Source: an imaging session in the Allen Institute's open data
# The eye chooses the cells: familiar pictures in the upper layers of mouse visual cortex

Two neurons in this mouse's primary visual cortex respond strongly to the same photograph, yet they tend to take turns. One answers flash after flash for several seconds while the other is quiet. Then they trade places, although nothing on the screen has changed. What has changed is the eye, which has jumped sideways.

This handover is the main feature of the session. After long training, each picture drives only a handful of the recorded cells, and the membership of that handful depends on where the eye points. In the strongly driven cells, eye position predicts single responses far better than running or pupil size does, and it accounts for much of what looks like noise and slow drift. The mouse, meanwhile, is being paid to notice when the picture changes. Its own eye movements rearrange the cortical response about 13 times a minute, yet on average it licks no more after them than usual.

## The circuit and the experiment

Excitatory cells in layer 2/3 of primary visual cortex (V1) combine signals arriving from the thalamus by way of layer 4, and send the result to higher visual areas. Each cell responds to particular patterns within a small region of the retina, its receptive field. Local inhibition keeps most of them quiet most of the time.

The Allen Institute imaged 108 of these cells, 175 micrometres deep, in a patch about 0.4 mm across in one adult male mouse. Roughly one in six looks less like a cell body than like one or more dendrites, perhaps from deeper neurons. The cells made the calcium indicator GCaMP6f, which brightens when they fire. Response sizes below are percentage changes in that brightness.

The head-fixed mouse watched one of eight natural pictures flash for a quarter of a second, every three quarters of a second, for an hour. Licking when the picture changed earned water, and licking too early postponed the change. A few flashes were omitted. The mouse had met these pictures in 14 earlier sessions. Five minutes of grey screen preceded and followed the task, and ten showings of a 30-second film ended the session.

This mouse was a runner and a guesser. It ran for 91% of the task, averaging 25 cm/s, and braked to lick about every four or five seconds. It caught 107 of 163 changes, typically in 0.51 s. After a poor first eight minutes it caught 80% for the next 51 minutes. It also made 789 saccades, the quick jumps of the eye, mainly horizontal. A typical one moved the pupil by 18% of its own diameter. That distance, one "saccade length", is the unit used here, and left and right refer to the eye camera's view.

A little screen light leaked into the microscope, which confirmed that the stimulus and imaging clocks agreed to within a frame. This light and the glow of surrounding fibres have been subtracted. Left in, they would make most cells appear to respond to the pictures.

## 1. Eye position decides which cells answer a picture

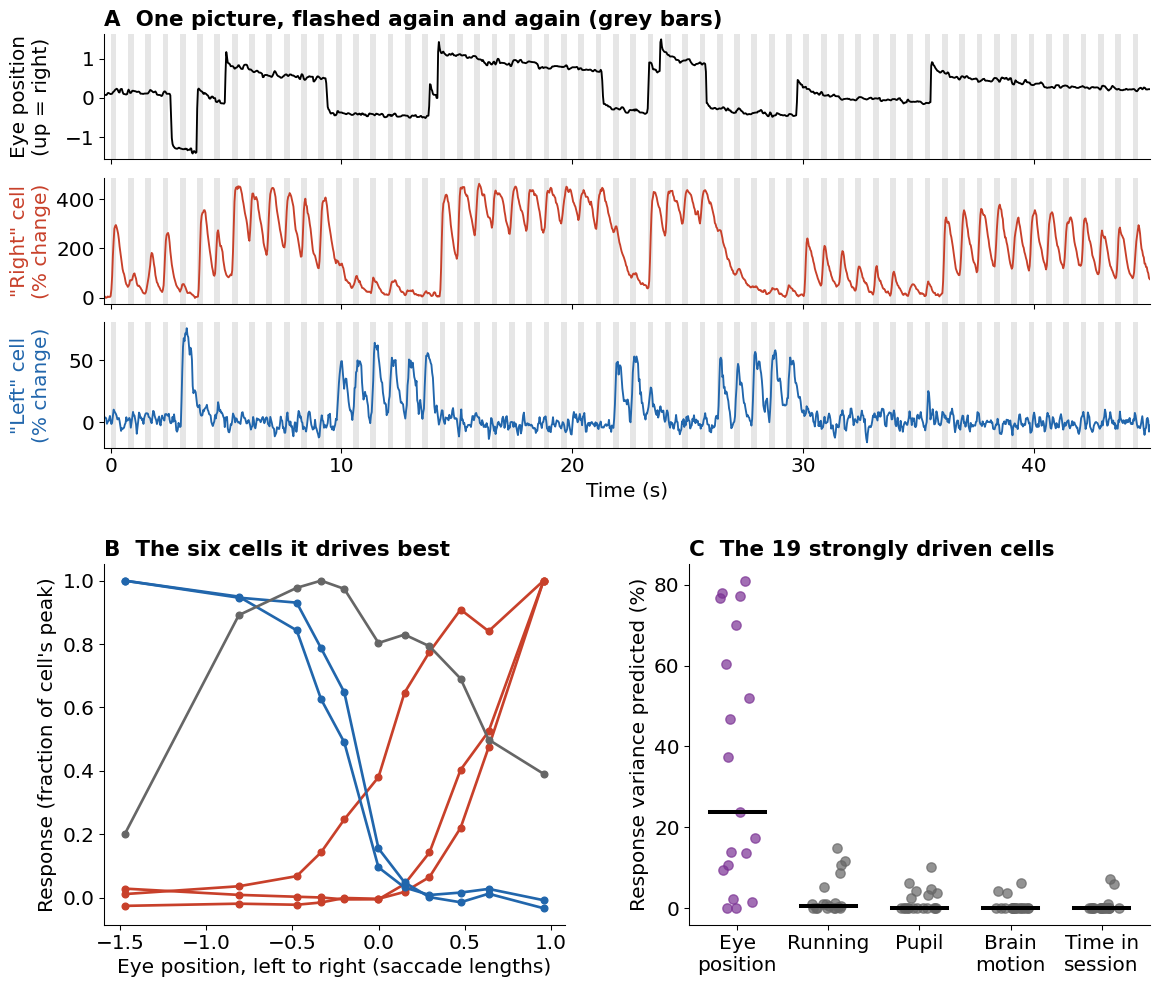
The most effective picture drove six cells strongly. Three responded when the eye lay to the right, two when it lay to the left, and one preferred a middle position (panels A and B). Cells of opposite preference sat as little as 53 micrometres apart.

The exchange was complete by the first flash after a saccade. Across 45 rightward saccades, the strongest "right" cell raised its response from 45% to 277%, while a "left" cell fell from 44% to 10%. Leftward saccades reversed both. About half a saccade length separated near-maximal response from near-silence in the "left" cells.

The dependence extended beyond this picture. Of the 35 cells that responded to any picture, 26 depended on eye position more than chance allows. Nineteen cells were strongly driven, with mean responses above 5%. In these, eye position predicted a median 24% of the flash-to-flash variance on held-out trials, and in seven it predicted 52 to 81% (panel C). Running predicted a median of 1% and never more than 15%. Pupil size, brain motion and elapsed time typically predicted nothing. The seven cells kept their dependence when the mouse was running and the last saccade was more than three seconds old, so it was not a passing jolt from the movement.

Not every cell was so sensitive. In the second and third most strongly driven cells, eye position predicted only 14% and 17% of the variance, and across all 35 the median was 10%.

The likely mechanism is simple. Turning the eye slides the picture across the retina, carrying an edge or texture into one receptive field and out of another. The alternative is a signal about the eye's posture that turns each cell's visual response up or down. Eye position had almost no effect on a cell during pictures it did not respond to, as both accounts predict. Four of the most sensitive cells responded to more than one picture and preferred the same side for each. Three others switched sides between pictures, which would favour the sliding image, but each may mix signals from more than one neuron. Receptive fields were not mapped, so the session cannot decide.

## 2. Much of the apparent noise and drift comes from the eye

Cells that fluctuate together across repeats of a stimulus are often assumed to be wired together, and cells that fluctuate in opposition to inhibit one another. The two cells in the opening example look like rivals, with a correlation of −0.74. With eye position accounted for, that correlation was −0.01. Among 27 pairs of strongly driven cells that shared a picture, 15 of them formed by the six cells above, the average size of the correlation halved, from 0.31 to 0.15.

Some partnerships survived. The two "left" cells, 122 micrometres apart, went only from 0.94 to 0.75. They may share inputs, or they may register eye movements finer than the camera could.

The eye also crept leftward by half a saccade length between the first and last thirds of the task. Over that time the strongly driven cells changed their responses by a median 49% of their mean, some rising and some falling. At matched eye position the change was 19%. Three cells still changed by about their whole mean response, so gaze does not explain all drift. But much of what resembles a changing cortex was probably a stable cortex receiving a shifted image. A recent preprint on the foveal part of marmoset V1 likewise attributes most firing-rate variability to small eye movements (Ressmeyer et al., 2026, bioRxiv).

## 3. The familiar pictures use few cells, and a film wakes many others

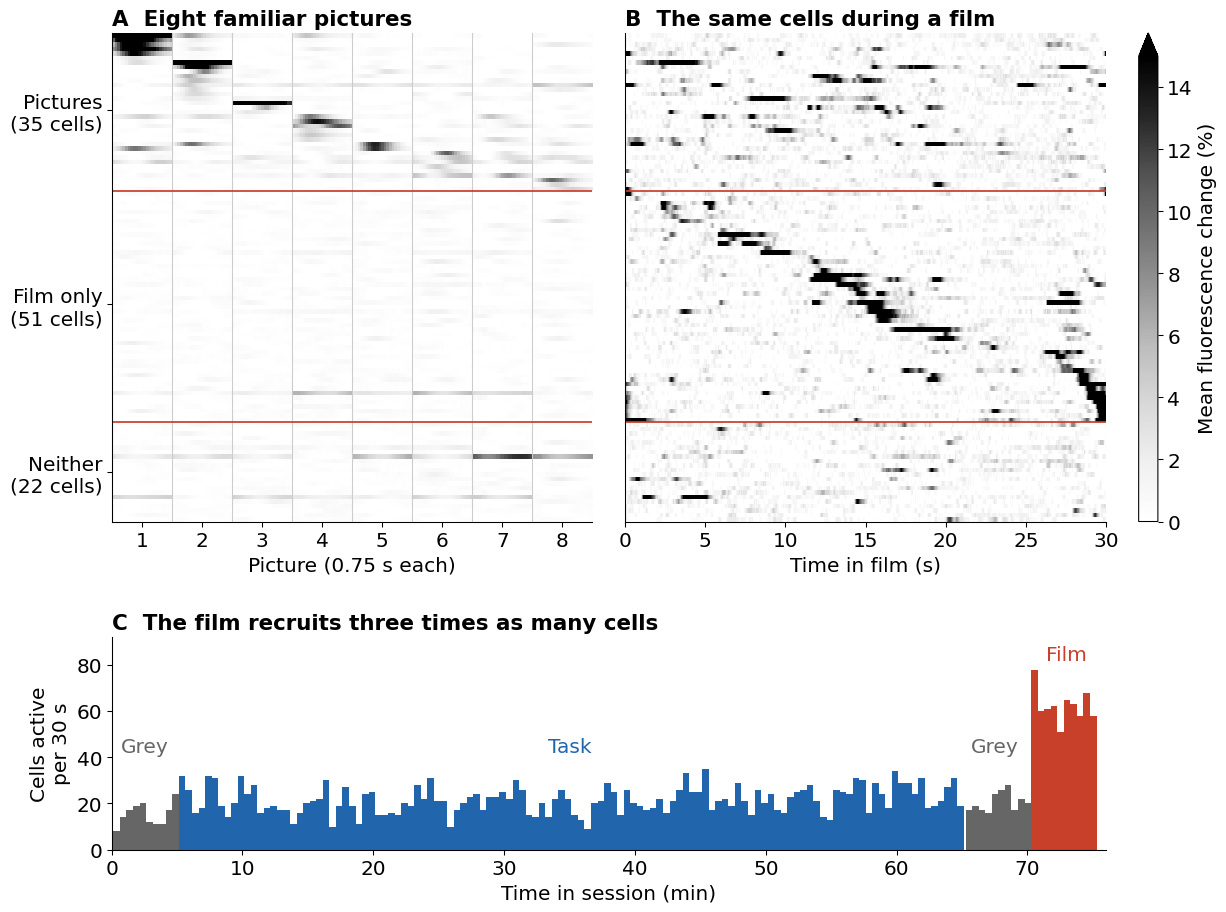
Each picture drove between 3 and 11 of the 108 cells by at least 2% (panel A). In all, 35 cells met that mark, 23 of them for a single picture. Lowering the mark to 1% gives 54. The load was very uneven: one picture accounted for 43% of the summed response, and a single cell for a quarter.

Appearance and disappearance were carried by nearly separate cells. Twenty-seven responded when a picture came on, the strong ones reaching half their peak in about 85 to 185 ms. Nine, about half of them apparently dendrites, responded when particular pictures went off, and only one did both. The grey gap between flashes therefore has its own picture-specific activity.

Most of the remaining cells were capable of vigorous visual responses. The film drove 66 cells at repeatable moments, including 51 that had no reliable average response to any picture (panel B). These 51 rose from a median of one calcium transient every seven or eight minutes in the task to 2.2 per minute in the film. In a typical half-minute, 22 cells were active during the task, barely more than on the grey screen, and 62 during the film (panel C). A half-minute of the task held only one to four pictures, however, and over five minutes the counts were about 70 and 106. The total rate of transients rose only 1.6-fold, so the film mainly spread activity over more cells. Arousal is an unlikely cause. The mouse ran less during the film, and its pupil had been almost as wide in the last five minutes of the task, when these cells were still quiet.

Twenty-two cells, a fifth of the sample, responded reliably to neither pictures nor film. Silence during the task thus probably reflects mostly what was shown, although the film also came last and demanded nothing of the mouse. The film offers motion and hundreds of views, giving a selective cell many more chances to meet its feature. Familiarity may contribute too, since excitatory cells in this task are more selective for familiar than for novel pictures (Garrett et al., 2020, eLife). This session had no novel pictures to separate the two explanations.

## 4. Sixteen cells can name the picture, but the code shifts with gaze

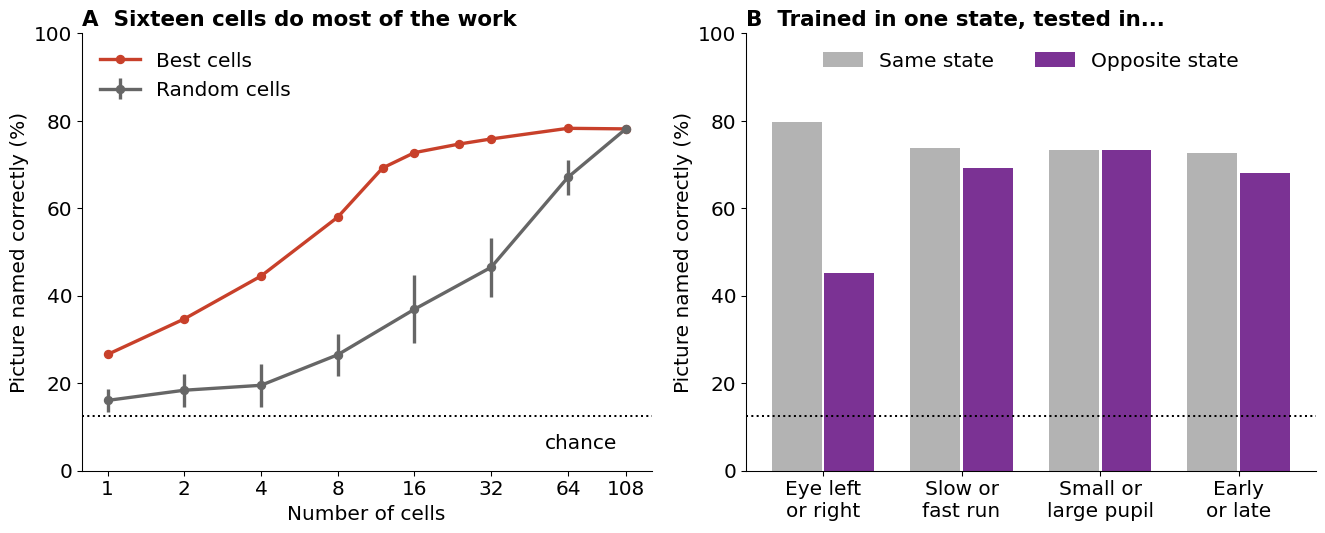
From a single flash, the whole population identified which of the eight pictures had appeared 78% of the time, against 12.5% by chance. The best 16 cells reached 73%. Sixteen random cells reached 37%, and 64 random cells 67% (panel A). Activity in the following grey gap alone gave 74%, so leaked screen light is not the source. This concentration agrees with the finding that a few strongly responding V1 cells carry most of the information about a natural image (Yoshida and Ohki, 2020, Nature Communications).

The pattern that names a picture moves with the eye. A readout trained with the eye to one side scored 80% there, but only 45% with the eye to the other side, about 1.2 saccade lengths away (panel B). Discounting the eye's slow creep over the hour, it scored 56%. The same transfer cost about five points between slow and fast running or between early and late trials, and next to nothing between small and large pupils.

The cells consequently report where the eye is as well as what it sees. During the most effective picture they predicted 76% of the variance in eye position, and during the other pictures 15 to 60%. When a flash was omitted they predicted almost none, so the information rides on their visual responses.

The mouse's performance showed no clear dependence on gaze. It caught 85%, 72% and 82% of changes with the eye left, central and right. The patch itself was also equally informative at each gaze. A single readout trained on all eye positions scored about 80% with the eye left, central or right. Gaze changes which cells carry the picture, and a downstream circuit that pooled them need lose little.

## 5. Saccades, like real changes, boost the cells, but the mouse tells them apart

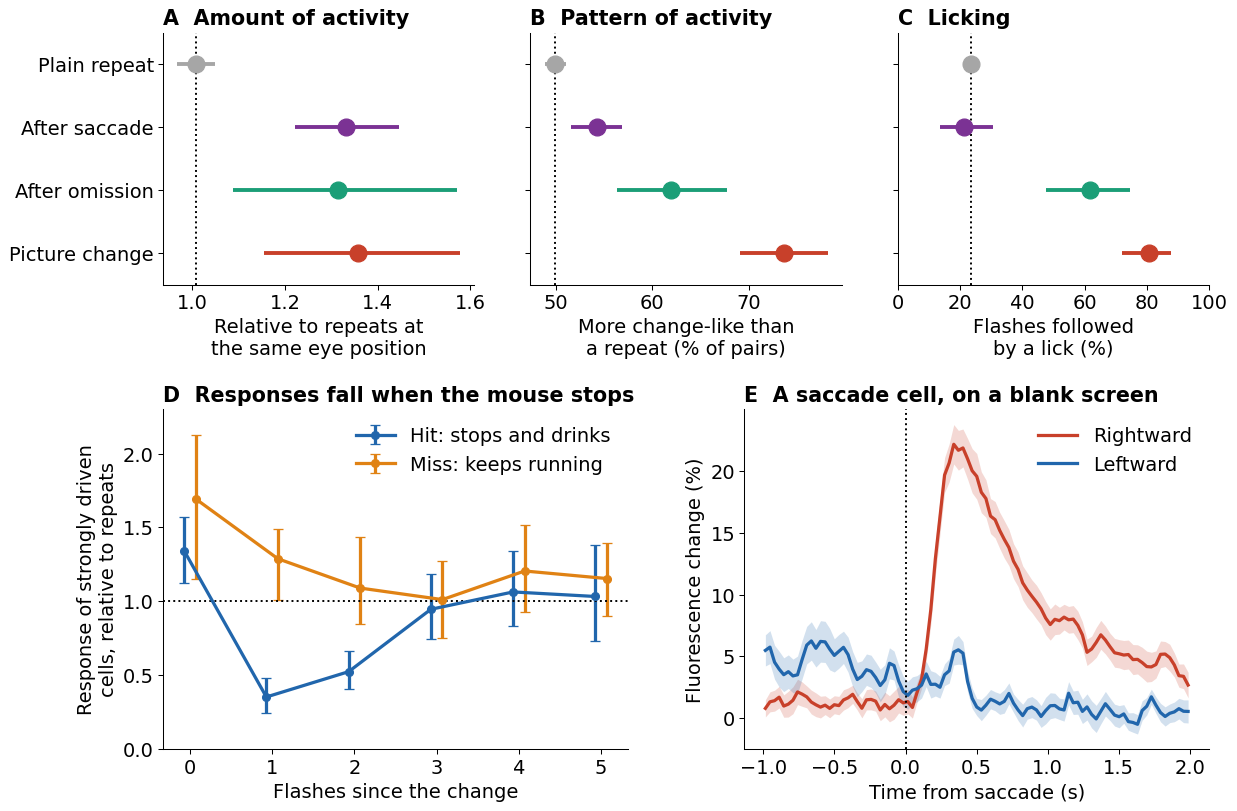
One account of this task holds that repetition weakens the synapses carrying the current picture. A new picture arrives through rested synapses, evokes a larger response and triggers a lick. This model correctly predicts that mice also lick after an omitted flash, which gives the synapses time to recover (Hu et al., 2021, PLoS Computational Biology).

These cells and this mouse fit that far. Compared with repeats at the same eye position, a changed picture raised total activity 1.36-fold, and the flash after an omission raised it 1.31-fold. During its good 51 minutes, when it had held off for a few flashes, the mouse licked at 81% of changes and 62% of flashes after an omission, against 23% of plain repeats. No cell responded significantly to the omission itself, and the mouse licked at only 6% of the gaps.

Saccades complicate the account. The first flash after a saccade raised activity 1.33-fold, perhaps because the shifted picture also falls on rested inputs. Yet the mouse licked at only 21% of these flashes (panels A and C; bars show 95% confidence intervals). Counting only distinct calcium transients, a real change did come out ahead, at 2.4-fold against 1.8 after a saccade and 1.6 after an omission. By either measure, though, a saccade excited the cells as much as an omission did and drew a third as many licks. The sheer amount of activity in this patch is unlikely to be what triggers the lick.

The pattern across cells sets real changes apart more clearly. A readout trained only to separate changes from plain repeats rated a true change as more change-like than a repeat 74% of the time, where 50% is chance. It gave 62% for flashes after an omission and 54% for flashes after a saccade (panel B), although the gap between those two depends on allowing for calcium left from the previous flash. One guess is that downstream circuits listen most to cells that adapt to the picture but tolerate small shifts. Another is that a copy of the eye-movement command vetoes the lick.

Saccades were also tied to what the mouse was already doing, and their average lick rate hides two opposite cases. Rightward ones accompanied acceleration and were followed by licks in 3 of 56 cases, whereas leftward ones accompanied braking and were followed by licks in 18 of 43.

Missed changes were not obviously failures of this patch. The cells identified the new picture 88% of the time on both hits and misses, and total activity was no smaller on misses. The pattern was somewhat more change-like on hits, but that difference was no longer significant once the poor start and end of the task were set aside.

## 6. Responses fall when the mouse stops, most steeply after a reward

The flash after a change evoked very different responses depending on what the mouse did. After a hit it stood drinking, and the 14 strongly driven onset cells gave only 0.35 of their usual response. After a miss it ran on, and they gave 1.29 (panel D). Averaged together, these trials would suggest very rapid adaptation, although the steep fall occurred only after hits.

Stopping explains part of this. Standstills at other times reduced responses to 0.45, and the few without licking did so too. Responses grew with speed and then levelled off. A slow walk gave about 0.75, and responses at a moderate 16 cm/s and at 34 cm/s differed by only 6%. Because this mouse seldom stood still, speed contributed little to overall variability.

Something about the hit itself seems to add to the fall. When an unrewarded lick brought the mouse nearly to a halt, the next flash still evoked about 0.75, twice as much as after a hit. And responses after hits recovered by the third flash, about two seconds later, while the mouse was still licking and moving at only about 7 cm/s. The reward, or the more complete halt that goes with it, may briefly deepen the suppression.

Pupil size added little. The pupil narrowed by 4% in the two seconds after a hit and widened by 9% over the hour. During running, responses with a relatively large and a relatively small pupil were within 4% of each other, although the range of arousal was narrow. The population predicted 30% of the variance in running speed and 9% of the pupil's fluctuations.

Locomotion is known to enlarge the visual responses of V1 excitatory cells. Release from inhibition is one proposed cause, though inhibitory cells also become more active (Pakan et al., 2016, eLife). This session cannot identify the route, but it shows responses shrinking within a second of a stop.

## 7. One cell reports saccades on a blank screen

One cell responded reliably to eye movements with no picture present (panel E). On the grey screen it became active after 74% of 72 rightward saccades and 4% of 50 leftward ones. Its signal began about 0.1 s after the movement and peaked near 0.35 s. Over the whole session, 70% of its transients fell within a second of a rightward saccade, where chance would give 13%. Bursts of running without a saccade barely moved it, and its slow decay looked like calcium, not a shake of the tissue. Several other cells responded to saccades on grey, all less reliably. One, apparently a cluster of dendrites, gave an equally large average response to leftward ones.

The cell's report depended on what was on the screen. In the task it answered about half of the rightward saccades, and fewest when they coincided with a picture's appearance. During the film it answered only 1 of 58.

Mouse V1 is known to receive a non-visual, direction-selective saccade signal from the pulvinar nucleus of the thalamus (Miura and Scanziani, 2022, Nature). This cell may be a recipient that patterned images suppress. It could instead be seeing the edge of the monitor move, or following the attempted head turns that accompany saccades in restrained mice (Meyer et al., 2020, Current Biology). Miura and Scanziani, using electrodes, found saccade responses in 66% of V1 neurons, so imaging probably reveals only the strongest.

## What this patch does

These cells give a sparse description of the picture that shifts with gaze, most simply because they describe the image on the retina. Running amplifies that description, and a fresh input, whether from a new picture or a new gaze, enlarges the calcium signal by about a third. Deciding whether the world or the eye has moved probably takes more than summing their activity.

All of this comes from one patch in one mouse, and several effects rest on fewer than 20 cells. Imaging of this kind misses most isolated spikes (Huang et al., 2021, eLife), and cells that never lit up would not have been counted. The quiet cells may therefore fire more than they appear to, and wholly silent ones may be more common.

